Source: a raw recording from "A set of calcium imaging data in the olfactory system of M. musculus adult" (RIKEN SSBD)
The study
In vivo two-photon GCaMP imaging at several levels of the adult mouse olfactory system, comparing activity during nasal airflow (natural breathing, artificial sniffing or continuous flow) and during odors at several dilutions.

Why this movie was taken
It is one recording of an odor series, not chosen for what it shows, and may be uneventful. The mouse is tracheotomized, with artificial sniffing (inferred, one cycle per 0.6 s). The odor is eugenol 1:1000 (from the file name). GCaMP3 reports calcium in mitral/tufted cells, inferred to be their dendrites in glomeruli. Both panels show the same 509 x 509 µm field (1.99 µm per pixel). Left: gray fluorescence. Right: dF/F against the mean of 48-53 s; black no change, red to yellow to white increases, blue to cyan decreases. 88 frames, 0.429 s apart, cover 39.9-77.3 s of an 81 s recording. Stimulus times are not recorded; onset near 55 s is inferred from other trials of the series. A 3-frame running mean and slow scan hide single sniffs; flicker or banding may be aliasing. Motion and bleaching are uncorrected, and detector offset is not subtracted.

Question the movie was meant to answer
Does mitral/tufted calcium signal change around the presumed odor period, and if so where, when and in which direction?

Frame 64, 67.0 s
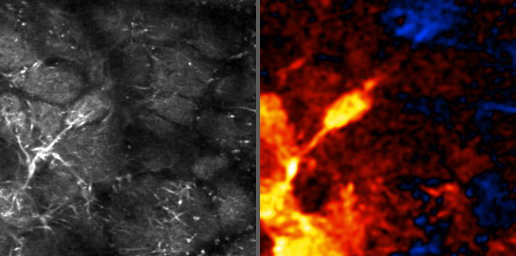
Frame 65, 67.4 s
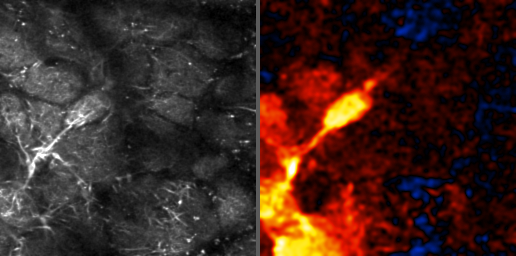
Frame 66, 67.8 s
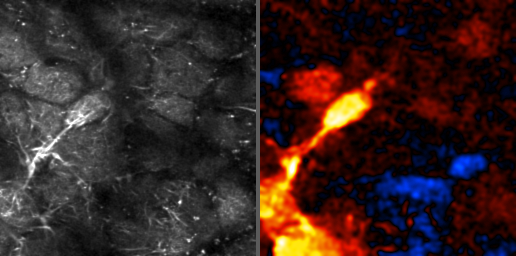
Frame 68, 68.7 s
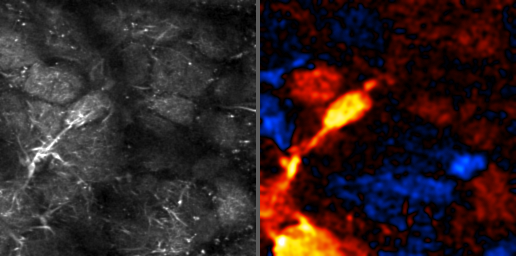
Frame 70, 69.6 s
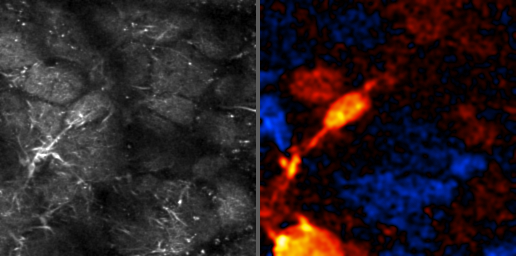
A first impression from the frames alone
A glomerulus nearly silent during the odor responds mainly at offset, for several seconds. Seen: the oval tuft holds only about 8% above reference during the odor, climbs to about 25% by 67.8 s across its whole area with a sharp border, brightens in raw GCaMP3, and decays to about 3% by 77.3 s. Its left-edge neighbour collapses over the same second. Known: juxtaglomerular interneurons inhibit mitral/tufted cells, and some bulb neurons respond at odor offset. Inference: eugenol may both drive and restrain this channel, with release unmasking the input. A second idea acts at the receptor: eugenol may block its own receptor above an optimum concentration, so the optimum is passed only as odor washes out. My notes say two other trials repeat the offset rise.

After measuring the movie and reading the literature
One glomerulus brightens mainly when odor ends
In one mouse, one of ten outlined olfactory glomeruli barely brightens while eugenol is presumably on, then brightens to about 30% above baseline as neighbors switch off and fades over several seconds, in three of three trials; this is an odor-offset response of a kind already published, and its cause is untested.

What cannot be tested comes first: no blank trial, no other dilution, no sensory-axon movie and no stimulus times were available. The cause of this response is therefore unknown.

What is seen is solid for one glomerulus in one mouse, in three of three trials. The oval glomerulus at x 52, y 84 rises only 5-8% when its neighbours first respond, creeps to 12-14%, then reaches 31-32% over 67.7-69.1 s and fades with a time constant of 3-5 s. The step is 11-13 times its pre-odor variation, all 13 tiles inside it rise, and 300 random regions before odor never exceed 8.6%. Drift is at most 0.1 pixel. Light spilling from neighbours falls as it rises, and a three-frame mean cannot create a rise lasting seconds. 'Nearly silent' is less secure: with haze subtracted, the odor period could be suppression of 5 to 24%.

Of ten outlined glomerular regions, three step up at offset in every trial: this one and two that are dimmed during odor; a fourth is weak. Only this one rises at offset without first dimming in the raw signal.

Release from inhibition, at about 45%, fits the slow climb as neighbours adapt, the recovery of dimmed areas, and the published proposal for such responses. Three measurements do not help it. The rise starts as early as the neighbours' fall, so no cause-then-effect order is resolved. Suppression of the target itself is not shown. And while the lower-right area loses and regains a sniff-locked signal, the target has at most a trace before odor and none above floor afterwards, so what drives it once released is unclear.

The first reader's second idea, that eugenol blocks its own receptor until it washes out, is not excluded. Other glomeruli stay bright for seconds, as lingering odor would give, though the target fades somewhat more slowly. A valve or flow transient is also possible without a blank trial, but six of ten regions do not rise.

In print, offset-responding mitral/tufted glomeruli are established. The nearest paper, PMC13066794, images the same dendrites in awake mice with eugenol among its odors, finds separate onset and offset populations lasting seconds, and proposes release of inhibition. Whole-field patterns here do not invert as theirs do: onset and offset maps correlate at +0.84 because several glomeruli stay bright. The probable source paper could not be read. What remains new is one clean example under artificial sniffing, which makes changes in the animal's own breathing an unlikely cause (inference).

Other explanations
1. Peripheral non-monotonic input (receptor block, OSN silencing or inverse agonism at high eugenol, optimum passed on washout), about 25%. For: two glomeruli stay bright for 2 s or more after offset, tau 2.1-3.6 s, consistent with lingering odor; no lag behind neighbours. Against: target tau 3.0-5.0 s is somewhat longer; no axon or dilution test. 2. Intrinsic or network rebound including cortical feedback, about 17%. For: OFF rebound is common in M/T glomeruli. Against: lasts several seconds (inference). 3. Air-valve or flow transient, about 11%. For: no blank trial; 3 of 10 ROIs step up together. Against: 6 of 10 show no rise or fall; target has little sniff-locked signal. 4. Motion, focus, haze, averaging or display artefact, about 2%. Against: checks.

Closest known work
Nearest: PMC13066794 (opened): M/T dendritic glomeruli, Thy1-GCaMP6f, awake mice, 5 s odors including eugenol; separate ON and OFF populations, anticorrelated, lasting seconds; release of inhibition proposed. Same: compartment, odor, OFF glomeruli, duration. Differs: awake, natural breathing, population analysis. Left as new: only one example glomerulus under artificial sniffing with a slow ramp during odor; no new mechanism. My whole-field ON/OFF tile correlation is +0.84, unlike their anticorrelation, because some glomeruli stay bright. Others opened: PMC4219419, occasional mitral off responses, none in almost 1000 eTC-odor pairs; PMC3578271, juxtaglomerular OFF cells; PMC6397952, M/T cells sensitive to concentration decrements; PMC11908152, non-monotonic M/T glomeruli explained by inhibition; PMC8059884, slow or prolonged glutamate input; PMC7198493, silencing of OSNs lacking OMP by depolarization; PMC7335155, mixture antagonism in OSNs; PMC6597857, inhalation-linked M/T suppression.

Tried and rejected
Drift, duplicates, saturation: negligible. Haze: wrong sign for the offset rise. The 3-frame mean can blur timing by about one frame but cannot create a rise lasting many frames; the reference window sets the zero, not the step; the file is an excerpt (39.9-77.3 of 81 s), so full recovery is not seen. True suppression of the target: depends on subtraction factor, not claimed. Timing order: tested, unresolved. Sniff alias: positive control works in small glomerulus (4-6%) and lower right (about 2%); target has at most a trace before odor. Tile-noise null inflated by dark tiles (99th percentile 18-20%), replaced by random-ROI null. Exponential fits failed for several ROIs that were already below reference or noisy. My first draft said 15-20 s.d. and 'few glomeruli' rise; corrected to 11-13 and 3 of 10.

